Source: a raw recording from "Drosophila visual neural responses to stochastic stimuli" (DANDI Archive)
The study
The authors image neurons of the motion-detection circuit in the optic lobe of living Drosophila by two-photon microscopy while the flies view visual stimuli. They alter ion channel expression in single cell types to ask how the timing of inputs to the direction-selective T4 and T5 cells sets the speed tuning of motion detection.

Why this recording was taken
It is one of many in the collection, from a female control fly with no manipulation listed (Tm3_ArcLD); other flies carry RNAi against cacophony or slowpoke in Tm3. It was not chosen for what it shows and may be uneventful. Tm3 neurons, excitatory medulla inputs to T4, carry the voltage indicator ArcLight, which dims slightly on depolarisation. One grey panel shows fluorescence (excitation 930 nm). The clip lasts 59.69 s (195 frames, about 0.31 s apart, each averaging 4 raw frames), from raw frames 7876-8655 of 10060. Times assume 13 Hz; the series header says 3 Hz, taken to be an error. Stimulus content and times in the clip are not stored. Stored frames appear already motion-corrected, so black margins and jumps may occur. There is 1 px smoothing, fixed contrast and no bleaching correction; averaging may hide fast signals, and voltage signals may be too small to see. Stripes or uniform flicker are probably stray stimulus light. Scale and orientation are unknown.

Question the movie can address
Does ArcLight fluorescence in Tm3 neurons change visibly during the clip, and if so where and when, as distinct from movement, noise or stray light?

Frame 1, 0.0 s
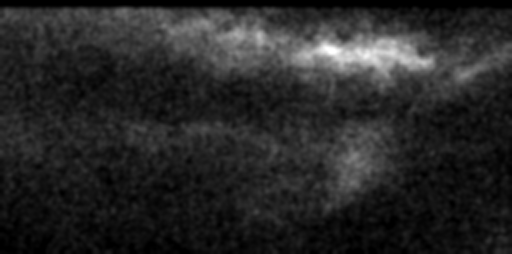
Tm3 neurons carry brightness-increase signals through the fly's medulla. In other work each Tm3 sends a neurite from a cell body outside the neuropil, collects input from lamina L1 terminals across several neighbouring columns, and sends an axon that contacts T4 in the deepest medulla layer, M10, before ending in lobula layer Lo4 (PMC4496578). Its axon carries the vesicular acetylcholine transporter, so it probably excites T4 with acetylcholine (PMC5413067). L1 is glutamatergic and is hyperpolarised by brightening; Tm3 then depolarises, through loss of glutamatergic inhibition together with GABAergic circuits (PMC6845231). Tm3 responds transiently, whereas Mi4 and Mi9 are sustained (PMC12672718), a difference that may help set T4's speed tuning. The wider study asks whether Cacophony calcium channels and Slowpoke potassium channels shape that timing; this control fly gives the normal condition.

In this frame, ArcLight marks dense Tm3 membrane in a continuous strip of arbors, brightest along one stretch. Beyond a dim gap lie a fainter band and a diffuse patch. These may be a second arbor layer, making the gap a layer with few Tm3 branches, or lobula terminals, making it tissue crossed mainly by axons. Because brightness also depends on expression, membrane density and focus, one frame cannot give voltage: depolarisation should appear as a slight dimming without a matching shift of the arbors.

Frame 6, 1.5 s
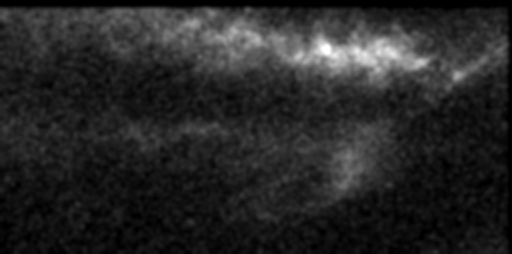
The Tm3 population shows no voltage change that stands out over this 1.5 s. The densest arbor stretch keeps its overall brightness to within about 2% of its starting level, and its brightest varicosity-like spot persists, changing only in fine texture, which photon noise can explain. Tm3 could still be signalling: ArcLight responses are expected to be small and brief, and columns responding at different moments would partly cancel across the strip.

What does change is mechanical. By 1.5 s the whole set of arbors has slid sideways by a small amount that correction has not fully removed, exposing a margin, while the arbor pattern is otherwise as before. The oblique neurite bundle beyond the strip's end looks sharper after the first frame, and faint fibres appear along the far edge of the diffuse patch at 1.5 s, but single frames are noisy enough for either to be chance, so neither shows refocusing. The fine processes suggested in the dim gap do not reappear reliably and may have been noise.

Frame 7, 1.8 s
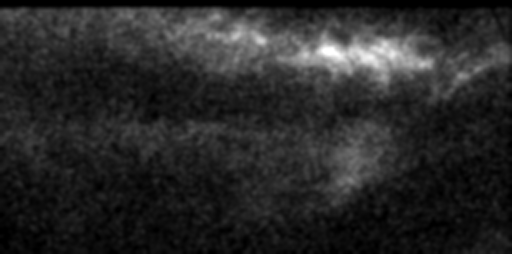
The brain most likely slid back sideways within about 0.3 s, carrying the Tm3 arbors with it: the correction margin disappears while the arbor pattern stays as similar to the previous frame as usual. There is therefore no good evidence that a different slice of the arbors came into focus. The brightest varicosity-like spot broadens into an elongated patch and the fibres along the diffuse patch fade, changes that photon noise can produce in single frames. The second band does not fade: it is a few percent brighter than at 1.5 s, as are the strip and patch, and its brighter segment is unchanged in level, only less distinct.

A shared rise of about 4% is the direction ArcLight would take on hyperpolarisation, but one frame is too little to separate that from ordinary fluctuation.

The oblique bundle beyond the strip's end now looks forked, so it may contain several Tm3 neurites diverging through the plane, although averaging raw frames during movement could double a single fibre. Muscle contraction or haemolymph pulsation may drive such displacements in a living fly, but neither is visible here.

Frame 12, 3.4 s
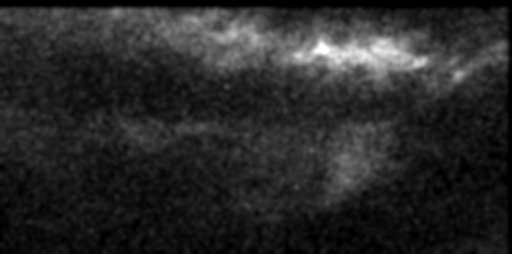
The Tm3 population brightens slightly late in this interval: from about 2.8 s the dense stretch runs some 4% above its level in the first two seconds, peaking near 6% at 3.1 s. The neighbouring dimmer arbors and the oblique neurite rise by a few percent too, and the second band rises by over 10%. The arbor pattern does not change with it, and the brightest varicosity-like spot stays in place, changing outline no more than neighbouring frames differ. Hyperpolarisation shared across the population would brighten ArcLight, but so would a slight change in depth or excitation, and without stimulus times or a voltage-insensitive marker these cannot be told apart.

The second band's brighter segment is clearer at 3.4 s as part of this shared rise, just as a thin sideways-shift margin returns. The rise was already under way at 3.1 s, so the margin is not needed to explain it.

One short stub beneath the bright strip recurs, though with varying contrast, so at least this process is probably a real Tm3 neurite or arbor tip entering the sparse layer. The oblique bundle mostly reads as one beaded fibre between 2.5 and 3.1 s, so the fork I described at 1.8 s was not reliable evidence of diverging neurites.

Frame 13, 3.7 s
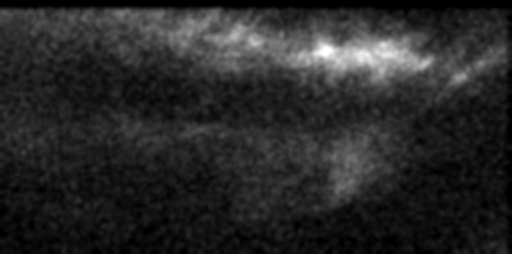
The Tm3 arbors again show no clear voltage response; this frame mainly catches them blurred by movement. The strip loses only about 2% of its brightness, within its usual fluctuation, but its fine structure is unusually soft: the sharp-edged membrane beside the brightest varicosity-like spot spreads into a broader glow and the spot rounds off. Depolarisation could dim ArcLight in one column and hyperpolarisation could brighten it in another, but neither would blur arbor outlines. The sideways displacement present at 3.4 s is only partly undone here, and the correction margin is partly filled, as expected if the brain slid back while the raw frames of this average were being taken. A small focus change could add to the blur but is not needed.

Across the sparse layer, the diffuse patch looks more elongated and the second band is some 6% dimmer than at 3.4 s, while its thin segment persists. A few-percent Tm3 response remains possible but cannot be resolved here.

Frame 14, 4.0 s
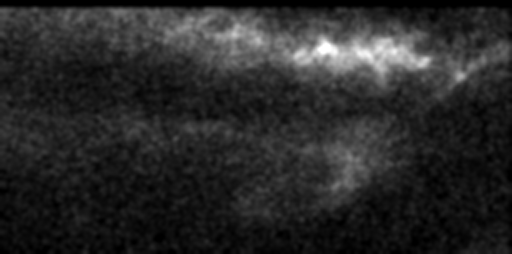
The Tm3 arbors regain their usual sharpness over this 0.3 s, most likely because the brain is now nearly still: the sideways displacement and its margin are mostly gone. In the densest stretch, the soft glow of 3.7 s resolves into separate clumps with darker gaps, and the brightest varicosity-like spot becomes wedge-shaped. These clumps may be overlapping arbors or varicosities; since each Tm3 spans several columns, they need not mark columns. The stub below the strip stands out more clearly in the same place, strengthening the case for a real Tm3 process entering the sparse layer.

The arbors also brighten. The dense stretch gains about 4%, returning to its 3.1 s peak, and the spot and oblique neurite gain about 4-5%, whereas the second band does not change overall. Hyperpolarisation would brighten ArcLight, but the gain arrives with the end of the blur, which alone raises small bright structures. A voltage contribution can therefore be neither shown nor excluded. The far side of the diffuse patch again shows a curved, fibrous edge without the margin, so the two do not depend on each other.

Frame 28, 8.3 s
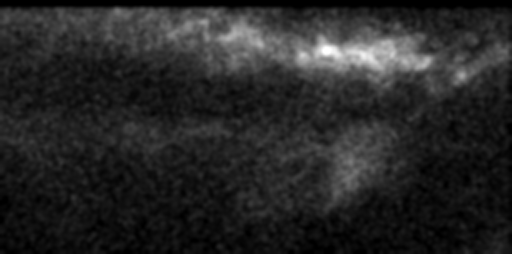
The Tm3 population stays slightly bright until about 7 s and then dims together. From 4.3 to 7.1 s the dense stretch runs about 3% above its level at the start of the clip; over the next 1.2 s it falls by some 6-7%, and at 8.3 s the neighbouring dimmer arbors and the second band are lower as well. The dense arbor stretch and its brightest varicosity-like spot keep their place and pattern. A shared dimming without rearranged arbors is what a modest population depolarisation would look like in ArcLight, but a small depth change or a drop in excitation would dim all layers in the same way, and no stimulus time is available to decide. Brief responses in single columns could still be hidden.

The small structural differences are no larger than noise between frames. A short point on the brightest spot recurs after 5.5 s and is probably a real branch. The stub below the strip mostly broadens into a vague tuft, so my 4.0 s case for a discrete neurite was too strong: it may be several overlapping arbor tips. At 8.3 s the oblique neurite bundle looks wider, with faint spots beside it, in that frame only.

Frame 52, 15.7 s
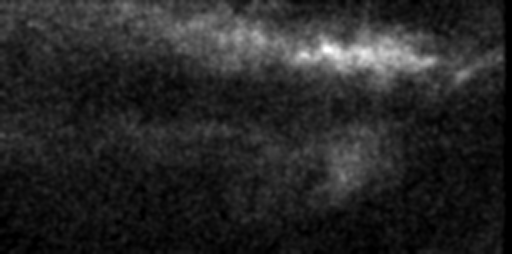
The Tm3 population recovers after 8.3 s and keeps a roughly steady ArcLight level until about 14 s, then dims across every layer as the brain moves. By 15.7 s the dense stretch is about 8% below that level, the diffuse patch about 13% and the oblique neurite and second band about 16%. The dimming is shared, which depolarisation could produce, but it arrives with a displacement: the correction margin switches edges between 15.1 and 15.7 s, and the arbor pattern resembles that of earlier frames less than usual. The thinnest and deepest-lying structures lose most, as expected if the tissue slips partly out of the focal plane. Movement therefore explains it best, and any Tm3 response underneath is masked.

The oblique neurite's bead stays at one point on the fibre throughout, so it is probably a real swelling or a crossing of processes. At 10.8 s, and again at 13.2 and 14.5 s, a faint continuation can be made out past the bead. This suggests a neurite skirting the strip's end rather than stopping there, though a link to the diffuse patch is not shown. By 15.7 s the bead is streaked and the continuation has dimmed with the other processes.

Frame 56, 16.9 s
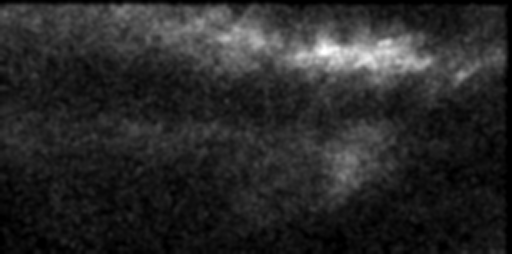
The Tm3 population reaches its dimmest point here and then recovers, most likely because the brain is displaced and returns. Around 16.0-16.3 s the dense stretch is about 6-9% below its level before 14 s, the diffuse patch about 16% and the oblique neurite about 15-19%; by 16.9 s all are back within a few percent. The arbor pattern is also least like that of earlier frames at 16.0 and 16.3 s, while the correction margin still lies on the side it switched to at 15.7 s. Depolarisation would dim ArcLight, but it would not rearrange the arbors, and in other work brain translation and deformation alter the light collected from labelled neurons (PMC12214772). A coincident Tm3 response cannot be excluded.

The brightest varicosity-like spot holds its place throughout. At 16.9 s a short bright segment stands out on the strip's outer edge, farther along, in that frame only. The diffuse patch looks more compact and brighter at 16.9 s because it is recovering from the dip. The oblique neurite's bead blurs at 16.0 s and is elongated again at 16.6 and 16.9 s, so the streak at 15.7 s may be a real stretch of fibre seen slightly out of plane.

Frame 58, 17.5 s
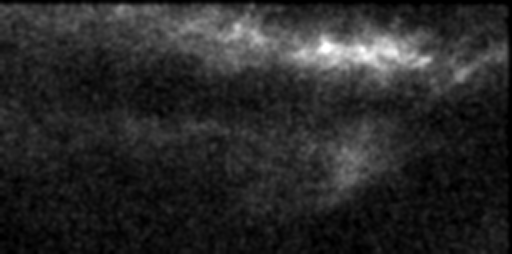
The Tm3 population completes its recovery from the displacement. The dense stretch returns to its earlier level by 17.2 s and is about 4% above it at 17.5 s, while the diffuse patch remains a few percent low. The side correction margin shrinks over the same 0.6 s, so the arbors are probably settling back towards their earlier plane rather than repolarising, although a small voltage contribution cannot be separated. The brightest varicosity-like spot keeps its place, flattening at 17.2 s and regaining its short point by 17.5 s; the point's repeated return to one place supports a real branch, even though its contrast in any one frame is noisy. The segment on the strip's outer edge fades by 17.2 s and is lost by 17.5 s.

The oblique neurite's continuation past the bead returns clearly at 17.2 s and is still strong at 17.5 s, after being weak during the dip. This strengthens the case for a fibre skirting the strip's end. The diffuse patch narrows, then broadens again, so its compactness at 16.9 s was no lasting change.

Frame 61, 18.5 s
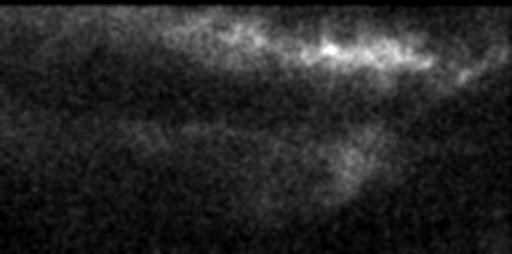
The Tm3 population dims again, by about 8-9% in the dense stretch between 17.5 and 17.8 s, and stays there through 18.5 s, some 4-6% below its level before the large displacement. The oblique neurite, the dimmer arbors and the diffuse patch fall by several percent too, so the change is shared rather than confined to one column. Unlike at 16 s, the arbor pattern keeps its usual form. A modest population depolarisation could look like this, but the side correction margin is still shrinking and disappears late in the interval, so the tissue has not fully settled and slight depth movement remains an equally good explanation.

The spot's short point disappears at 17.8 s and returns by 18.5 s in the same place, which further favours a real branch, with photon noise enough to hide it in single frames. The neighbouring clump that stood out at 17.5 s loses definition within 0.3 s and is then redrawn.

In the second band, the broader part looks like a short oblique streak at 18.5 s, in that frame alone, so it may be noise rather than a neurite. The oblique neurite's bead persists, with its continuation faint by 18.5 s.

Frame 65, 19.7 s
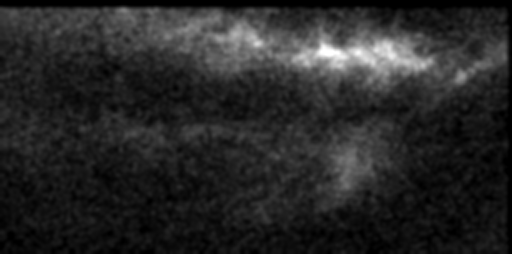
The Tm3 arbors stay slightly dim until 19.4 s, then brighten by about 8% in the dense stretch at 19.7 s. The dimmer arbors along the same strip and the oblique neurite rise by about 5-7% with it, whereas the diffuse patch and second band do not. The brightest varicosity-like spot extends into a wedge along the strip and nearby clumps stand out more, yet the arbor pattern as a whole is as usual and the correction margin has barely moved, so refocusing is not demonstrated. Hyperpolarisation could brighten ArcLight in the strip; a slight depth shift affecting the layers unequally could do the same. One frame cannot show whether the brightening lasts or which cause is right.

The oblique neurite keeps its bead, and its continuation is clear at 18.8 s and fainter at 19.4 and 19.7 s, further supporting a fibre skirting the strip's end. The second band's oblique streak is gone by 18.8 s and does not return as a streak, consistent with noise. The tuft below the strip narrows at 19.4 s, then spreads again, as overlapping arbor tips might.

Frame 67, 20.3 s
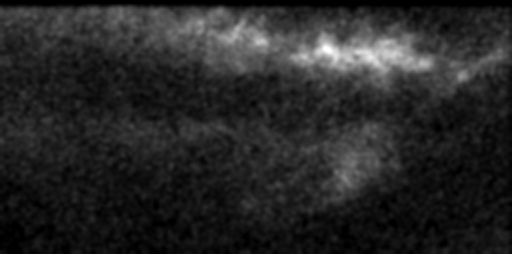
The Tm3 arbors hold the brightening of 19.7 s for one more frame, at about 2% less, then lose it: the dense stretch drops a further 6% by 20.3 s, back to its level before the step. The brightest varicosity-like spot contracts from a wedge to a compact patch by 20.0 s, then to a smaller peak with its short point back at 20.3 s. The diffuse patch and second band do not dim with the strip. Dimming confined to the strip is the direction and the kind of place a depolarisation might appear, and no displacement or change in the overall arbor pattern accompanies it. Even so, whole-strip changes of a few percent occur between many frames, so one step cannot be credited to voltage. The wedge was not a lasting hyperpolarisation.

The oblique neurite's bead stretches along its fibre at 20.0 s and is round again at 20.3 s, and a fine oblique line emerges in the dimmer arbor clump farther along the strip at 20.3 s, possibly a branch, but one frame cannot separate either from noise.

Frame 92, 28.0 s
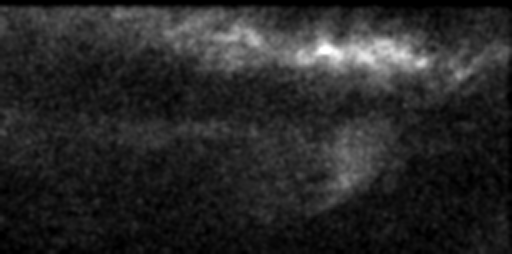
The Tm3 population holds its average ArcLight level for another 7.7 s, with no lasting dimming, though the whole strip flickers by about 2% from frame to frame. That flicker is shared between separate parts of the strip, so it is not photon noise; excitation, slight movement or synchronous voltage could each produce it. The brightest varicosity-like spot flattens and regains its short point while staying about as bright, so a large sustained depolarisation or marked bleaching is not evident; brief responses of a few percent could still be hidden.

The clearest differences come at 28.0 s and look structural. The diffuse patch shows a curved, tapering far edge, resembling the one at 4.0 s. Its recurrence suggests a real boundary, perhaps axons bundled along a neuropil's edge, although their identity is unknown. The oblique neurite's bead, compact from 24.0 to 26.8 s, breaks into streaks beside a faint parallel strand, reopening the possibility of several neurites there. The tuft below the strip, distinct from 24.0 to 26.8 s, fades too. Noise in a single frame, or a small focus change, explains these mixed changes better than voltage.

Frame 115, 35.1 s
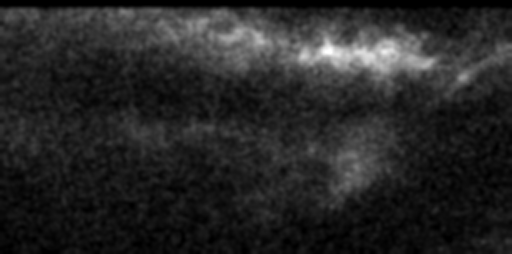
The Tm3 population holds its average ArcLight level for another 7.1 s, so there is still no sustained depolarisation shared across columns. Two brief dips stand out: at 29.5 and 30.5 s the dense stretch falls by about 6% for a single frame and returns by the next, and the dimmer arbors and diffuse patch fall by a few percent with it. The arbor pattern keeps its form. A short population depolarisation could do this, but so could a momentary loss of excitation or a depth jerk, and nothing in the clip marks a stimulus then.

The brightest varicosity-like spot broadens at 29.2 s and is smaller afterwards, then broadens again at 33.8 s, which fits noise better than voltage. The oblique neurite reads as one beaded fibre from 29.2 s and is gently curved by 35.1 s, so the parallel strand at 28.0 s was weak evidence for several neurites. At 29.2 s its continuation can be followed across the sparse layer toward the diffuse patch. That makes a link more plausible, perhaps an axon leaving the medulla; its loss from other frames is within photon noise.

The diffuse patch's tapering edge weakens, partly returns at 33.8 s and is blunt by 35.1 s.

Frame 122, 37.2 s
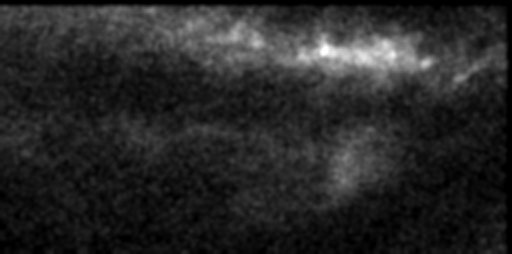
The Tm3 population dims across all layers for about 2 s as the brain shifts again. The dense stretch falls to about 5-6% below its usual level at 36.3-36.6 s, the diffuse patch to about 11% below at 36.3 s and the oblique neurite to about 11% below at 36.6 s; by 37.2 s they are partly recovered. Shared dimming is what depolarisation would give, but here the outer correction margin shrinks, is absent at 36.3 s and returns by 37.2 s, with a second margin at the side, just as around 16 s. Brain displacement with a slight depth change is therefore the likelier cause, and any Tm3 response is masked.

The second band's thin segment loses about a quarter of its brightness at 36.0 s and reappears as a faint, curved line, so its persistence at one place supports a real Tm3 process near the focal plane. The brightest varicosity-like spot broadens at 35.4 s, then becomes a compact peak by 37.2 s. The oblique neurite's continuation reaches into the sparse layer at 35.7 s but is weak on average through the dip. A small spot at the strip's end near this neurite, clearest at 37.2 s, may be a varicosity.

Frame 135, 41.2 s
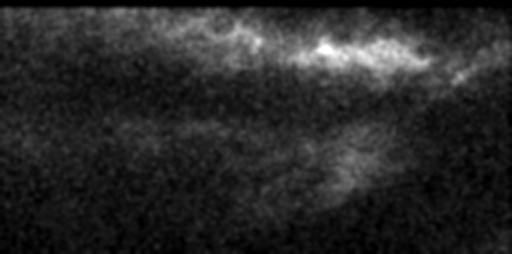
The Tm3 population returns to its usual ArcLight level after the displacement and shows no further lasting dimming. At 41.2 s the strip, second band, diffuse patch and oblique neurite are all about 5% brighter than the usual level, a shared single-frame rise that could reflect excitation or depth as readily as hyperpolarisation. The brightest varicosity-like spot broadens, narrows and regains its point, as noise would make it do.

The oblique neurite gives the most informative view so far. At 40.0 s its continuation runs as a thin, nearly straight line from the bead across the sparse layer to the near edge of the diffuse patch. The line lies on the same path as the partial views at 29.2 and 35.7 s, which favours a real fibre or bundle passing beside the patch, perhaps axons bound for a deeper neuropil, but it does not show that they branch there. Its fading by 40.6 s is within the noise of so faint a process, so the fibre need not have moved out of plane.

By 41.2 s the patch looks broader and streaked, in step with the general rise. The spot at the strip's end mostly joins its tapered tip, so it may be an arbor tip rather than a separate varicosity.

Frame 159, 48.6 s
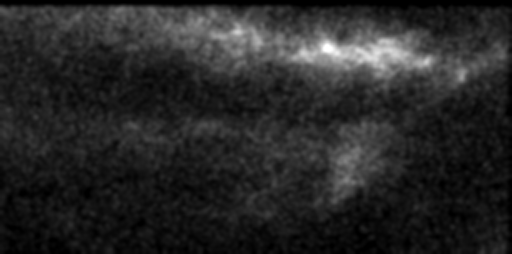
The Tm3 population shows no lasting dimming over these 7.4 s, but it brightens slightly from about 45 to 47 s. During that time the strip, second band, diffuse patch and oblique neurite all run about 3-5% above their average before returning by 48.6 s. Because every layer rises and the arbor pattern does not change, excitation or slight depth drift is at least as likely as a shared hyperpolarisation. The brightest varicosity-like spot is compact until 43.7 s, blends into neighbouring clumps at 44.9 and 46.2 s, then stands out again by 48.6 s, while its own brightness changes no more than the rest; responses of a few percent could still be hidden.

The diffuse patch loses the broad, streaked look of 41.2 s by 42.5 s. It keeps a brighter core that tapers at its far end, most clearly at 44.9 and 48.6 s, with a dimmer flank. This recurring shape suggests real membrane, perhaps axons converging into a bundle, or terminals, though which is unknown.

The oblique neurite's continuation past the bead is clear at 42.5 s and harder to follow later, further supporting a fibre skirting the strip's end. The bead turns more upright by 48.6 s, in that frame.

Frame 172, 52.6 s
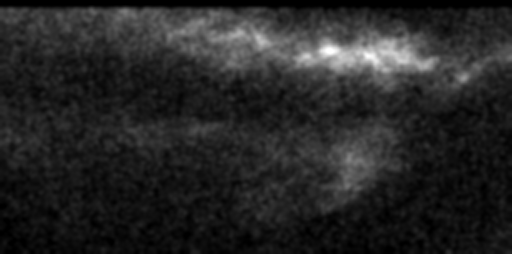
The Tm3 population holds its ArcLight level for another 4 s, with no dimming shared across columns, so a large sustained depolarisation is still not evident; responses of a few percent could be hidden.

A small satellite spot beside the brightest varicosity-like spot stands out at 49.2, 49.8 and 51.4 s, merges into the surrounding arbor at 50.5 and 52.0 s, and looks elongated by 52.6 s. Its return to one place suggests a real neighbouring varicosity or branch. Voltage could modulate its brightness, but its changing shape and the redrawn clumps around it favour focus and noise.

The oblique neurite's bead tilts along the fibre at 49.2 s, turns upright again at 52.0 s and tilts back by 52.6 s, so the upright form at 48.6 s was no lasting change. Its continuation is clear at 49.8 s and nearly lost by 52.6 s. The diffuse patch's curved far edge is also visible at 52.6 s, as at 4.0 and 28.0 s, supporting a real tissue boundary.

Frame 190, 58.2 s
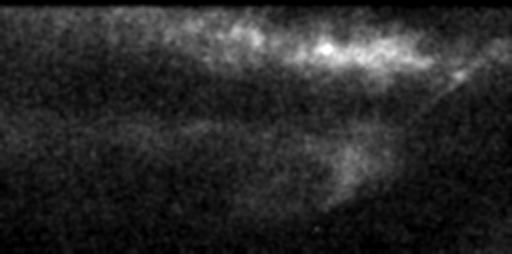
The Tm3 population keeps its average ArcLight level for another 5.6 s and shows no marked bleaching: after nearly a minute the strip is within a few percent of where it began. It is not perfectly steady. Around 57.5-58.2 s the diffuse patch runs about 6% above average, while the dense stretch is about 4-5% high in two of three frames and 3% low at 57.8 s between them. Voltage could contribute, but such steps are not tied to any known stimulus and would need averaging over stimulus times. The brightest varicosity-like spot stretches along the strip at 54.5 s, regains its point at 56.3 s, flattens at 57.2 s and is round and compact by 58.2 s. Its satellite fades into the arbor at 53.5 s, returns by 54.5 s and is weak again by 58.2 s. Photon noise can explain these changes of outline.

The oblique neurite's continuation reaches toward the diffuse patch at 53.5 s, shortens, then returns as a thin straight line by 58.2 s. Its repeated return along the same path further supports a real fibre skirting the strip's end, perhaps an axon, though no branching onto the patch is visible. The patch's tapering far edge is sharp again at 58.2 s, consistent with a stable tissue boundary.

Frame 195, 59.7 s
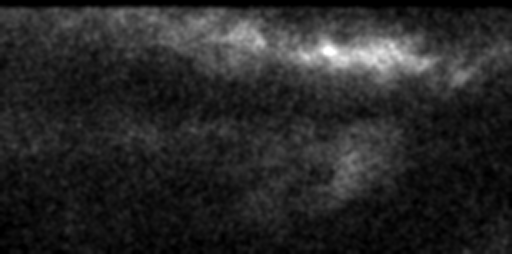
The Tm3 population ends the clip with the same ArcLight level and no dimming shared across columns. The brightest varicosity-like spot leans into the neighbouring membrane at 58.5 s, regains its point at 58.8 and 59.1 s, and is compact again by 59.7 s. A short oblique segment farther along the strip stands out only at 58.5 s, so it could be noise or a branch briefly in focus.

The last 0.3 s is mainly a loss of sharpness in the finest processes. The oblique neurite's bead broadens, its continuation, still visible at 59.4 s, disappears, and the second band's thin segment and the diffuse patch's tapering edge soften. The densest arbors stay about as bright, so slight refocusing or movement is likelier than depolarisation.

Over the minute, then, no voltage response can be separated from focus and noise. This does not show Tm3 was silent: few-percent or sub-frame responses would need averaging aligned to the stimulus.

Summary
Tm3 neurons relay brightness increases to T4. From other work, each Tm3 samples several neighbouring columns (PMC4496578); brightening hyperpolarises L1, and Tm3 depolarises through loss of glutamatergic inhibition together with GABAergic circuits (PMC6845231). Tm3 then probably releases acetylcholine onto T4 (PMC5413067), and its timing may help set T4's speed tuning. In this control fly, ArcLight marks a dense strip of Tm3 arbors, separated by a dim gap from a fainter band and a diffuse patch, which may be a second arbor layer or lobula terminals.

From 0 to 59.7 s the strip keeps its place and, on average, its brightness, falling only about 1% over the minute, so bleaching is slight. It is not constant. All layers dim together at about 15-16.6 s (strip up to about 8%, patch and oblique neurite about 15-17%) and again, more weakly, at about 35-37.5 s (strip 5-6%, patch and neurite 11%). Both dips come as the correction margins switch or shrink, and at 16 s the arbor pattern changes too, so brain movement best explains them. Smaller shared rises (about 3-7 s and 45-47 s) and steps (8.3, 17.8, 19.7-20.3, 29.5 and 30.5 s) come without a clear change in arbor pattern. At 59.7 s the fine processes soften.

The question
The movie answers this partly. Tm3 fluorescence does change visibly when measured, but no change can be assigned to voltage. The two largest dips, at 16 and 36 s, accompany displacement; another control fly in the collection shows dips of about 13 and 20% with margin shifts and loss of fine fibres, as movement would produce. The smaller changes lack such a mark. In particular, the 19.7 s brightening and its loss by 20.3 s were confined to the strip and oblique neurite, so hyperpolarisation and return are possible but unproven. The changed outlines of spots and fibres between most frames do not persist and fit photon noise. Stripes from stray light were not evident; weak uniform flicker cannot be excluded.

The movie cannot say whether Tm3 was silent. Responses of a few percent lie within the strip's own 2% flicker, opposite responses in different columns could cancel, averaging blurs fast signals, and stimulus times are missing.

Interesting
First, the oblique neurite has a persistent bead and, averaged over the minute, continues as one thin straight line past the strip's end to the near edge of the diffuse patch. It shows best in single frames such as 40.0 and 58.2 s, but its coming and going is noise rather than growth. It could be a Tm3 axon or bundle entering the second optic chiasm, the route Tm axons take to the lobula (PMC6797552). I am confident that the fibre is real, but not of its identity or any link to the patch. A z-stack with sparse single-cell labelling would test this.

Second, the diffuse patch has a curved, tapering far edge, clear in the average and in single frames (28.0, 58.2 s). This could be a neuropil boundary, converging axons or terminals. I am fairly confident of the edge and unsure of its cause. A neuropil counterstain and a presynaptic marker in Tm3 could distinguish these.

Third, the whole strip flickers by about 2% between frames, in step across its parts and largely with the patch, so this is not photon noise. It could be excitation, small depth movements or synchronous Tm3 voltage. I am confident of the flicker and unsure of its cause. Co-expressing a voltage-insensitive membrane marker, and aligning frames to stimulus times, would separate these.

